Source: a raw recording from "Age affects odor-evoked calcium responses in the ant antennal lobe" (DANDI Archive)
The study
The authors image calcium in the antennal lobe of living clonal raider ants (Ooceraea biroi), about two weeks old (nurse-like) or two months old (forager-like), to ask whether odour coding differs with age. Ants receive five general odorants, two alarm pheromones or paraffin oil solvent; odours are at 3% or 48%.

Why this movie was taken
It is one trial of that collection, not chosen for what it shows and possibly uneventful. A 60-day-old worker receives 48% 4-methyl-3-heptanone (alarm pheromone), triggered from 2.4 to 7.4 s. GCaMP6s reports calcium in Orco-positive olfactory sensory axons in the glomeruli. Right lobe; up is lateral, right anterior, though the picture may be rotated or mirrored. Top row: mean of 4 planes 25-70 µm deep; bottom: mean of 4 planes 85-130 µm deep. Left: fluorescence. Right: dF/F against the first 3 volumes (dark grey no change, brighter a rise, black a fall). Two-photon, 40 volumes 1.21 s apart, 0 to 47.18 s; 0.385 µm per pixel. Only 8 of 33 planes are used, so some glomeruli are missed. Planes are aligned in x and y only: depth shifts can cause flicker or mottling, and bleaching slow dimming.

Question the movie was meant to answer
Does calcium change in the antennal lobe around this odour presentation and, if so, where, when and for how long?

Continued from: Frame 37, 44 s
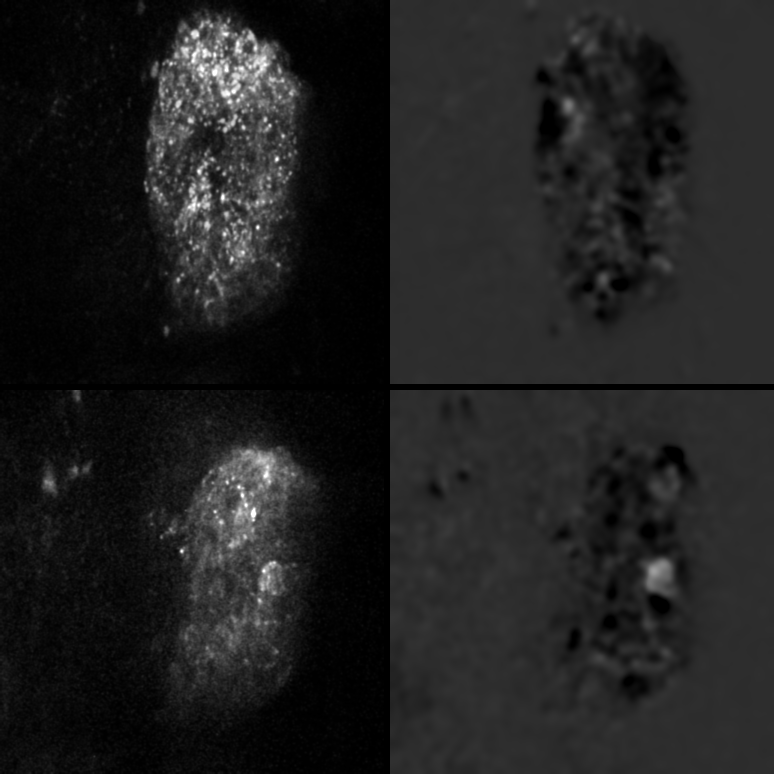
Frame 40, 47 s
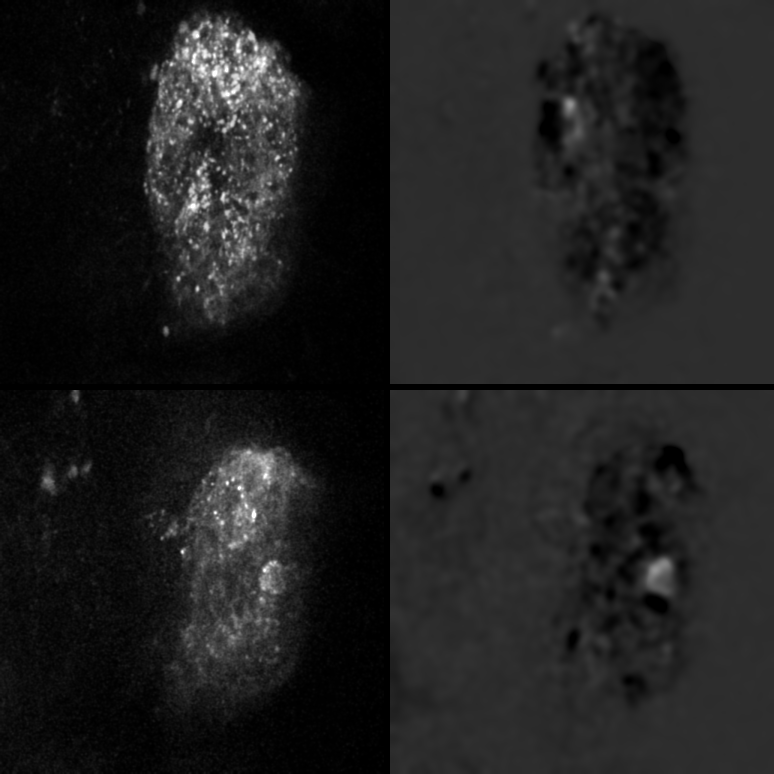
The dominant group of sensory terminals is still active when the recording ends at 47 s, nearly 40 s after the trigger ended, but only weakly compared with its peak. Its fluorescence dips to about 24% above baseline at 45 s and ends near 31%, about a third of the rise at 24 s. Recovery is therefore well advanced but incomplete. The second group fades to its own starting level beside the dark cap, though the deep lobe around it has dimmed by about a tenth, so a weak input could remain. This is consistent with its receptor neurons losing drive sooner. Bodies outside the lobe become bright-dark pairs at 46 s, so some of this late fading could be displacement.

In the shallow planes, a dark cluster at 45 s breaks up by 46 s, too briefly to suggest inhibition. The rise beside the smaller compact dark area strengthens again at 47 s; this adjacent bright-dark pair fits shifted varicosities, although local activity remains possible. The larger dark area near the brighter end is still nearly a fifth below baseline.

Overall, the alarm pheromone probably recruited two deep glomeruli within a few seconds: one strong and slow to recover, one weaker and waning earlier. Without a solvent trial or longer recording, lingering odorant and persistent firing cannot be separated.

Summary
Olfactory sensory neurons carry odour information from the antenna into antennal-lobe glomeruli, and GCaMP6s reports calcium in their axon terminals. In insects generally, each glomerulus collects axons sharing one receptor, so active glomeruli indicate which receptors an odour recruits. Here terminals were near baseline before the trigger at 2.4 s. Two compact deep groups along one flank, each about 12 to 13 µm across, began to rise at 5 to 6 s, while most deep neuropil stayed near baseline. A weaker inward band, clear at 10 s, was gone by 24 s. The dominant group, probably one glomerulus, kept climbing after the pulse and nearly doubled its fluorescence by 24 s. It lost a third of that signal in one volume at 25 s, held at about 50 to 70% above baseline to 40 s, then fell to about 31% at 47 s. The second group peaked near 38%, held to 17 s, and waned to its starting level by the end. Lingering odorant or persistent receptor-neuron firing probably sustained the input. Most shallow changes tracked tissue movement, but one area about 20 µm across, near the brighter end, lost about a fifth of its resting signal as the deep groups rose.

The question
Partly answered. Calcium rises in the antennal lobe around the odour presentation, in two compact deep groups of sensory terminals. The rise starts 2 to 4 s after the trigger. In the dominant group it peaks at 24 s and persists, at about a third of the peak, almost 40 s after the trigger ended. The second group is nearly back to its starting level by 47 s. Stable position, raw brightening and survival through tissue shifts support real calcium. A repeat trial in this ant and trials of the same odour in two other old workers also show a lasting rise on this flank, so the dominant response is probably repeatable. In this ant, propionic acid gave a weaker rise at about the same place, so specificity to the alarm pheromone is not shown. No solvent trial was available, recording ends before full recovery, and unseen planes may hold other responses.

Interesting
The dominant terminals stay active far longer than the pulse and usual GCaMP6s decay, and peak well after it. This could prolong an alarm signal, or merely reflect lingering odorant; in flies, strong odour pulses also prolong receptor-neuron firing, for unresolved reasons (PMC4994068). I am confident of the persistence, not its cause. Measuring odorant with a photoionisation detector while recording antennal neurons would separate these.

Activity narrows over time: the inward band fades first, then the second group, leaving one main input. Less sensitive receptors may drop out as odorant clears, or adapt faster. I am moderately confident, since movement and bleaching contribute. The sudden fall at 25 s is probably partly real, because it did not rebound when the mottling settled. A concentration series with longer recordings would test this.

The shallow area near the brighter end darkens smoothly from 5 to 6 s, stays low through tissue shifts and eases slightly after 30 s. Presynaptic inhibition could lower resting calcium there, or the odorant could silence those receptor neurons directly, as some odours do in flies (PMC3499765). A second old worker given this odour darkened similarly, but isopropanol in an old worker gave a slower, weaker fall, so my confidence is moderate to low. The dark cap beside the second deep group is weaker evidence, since its edge was already dark at 2 s. Solvent trials, a calcium-insensitive marker and GABA-receptor blockers would distinguish these.

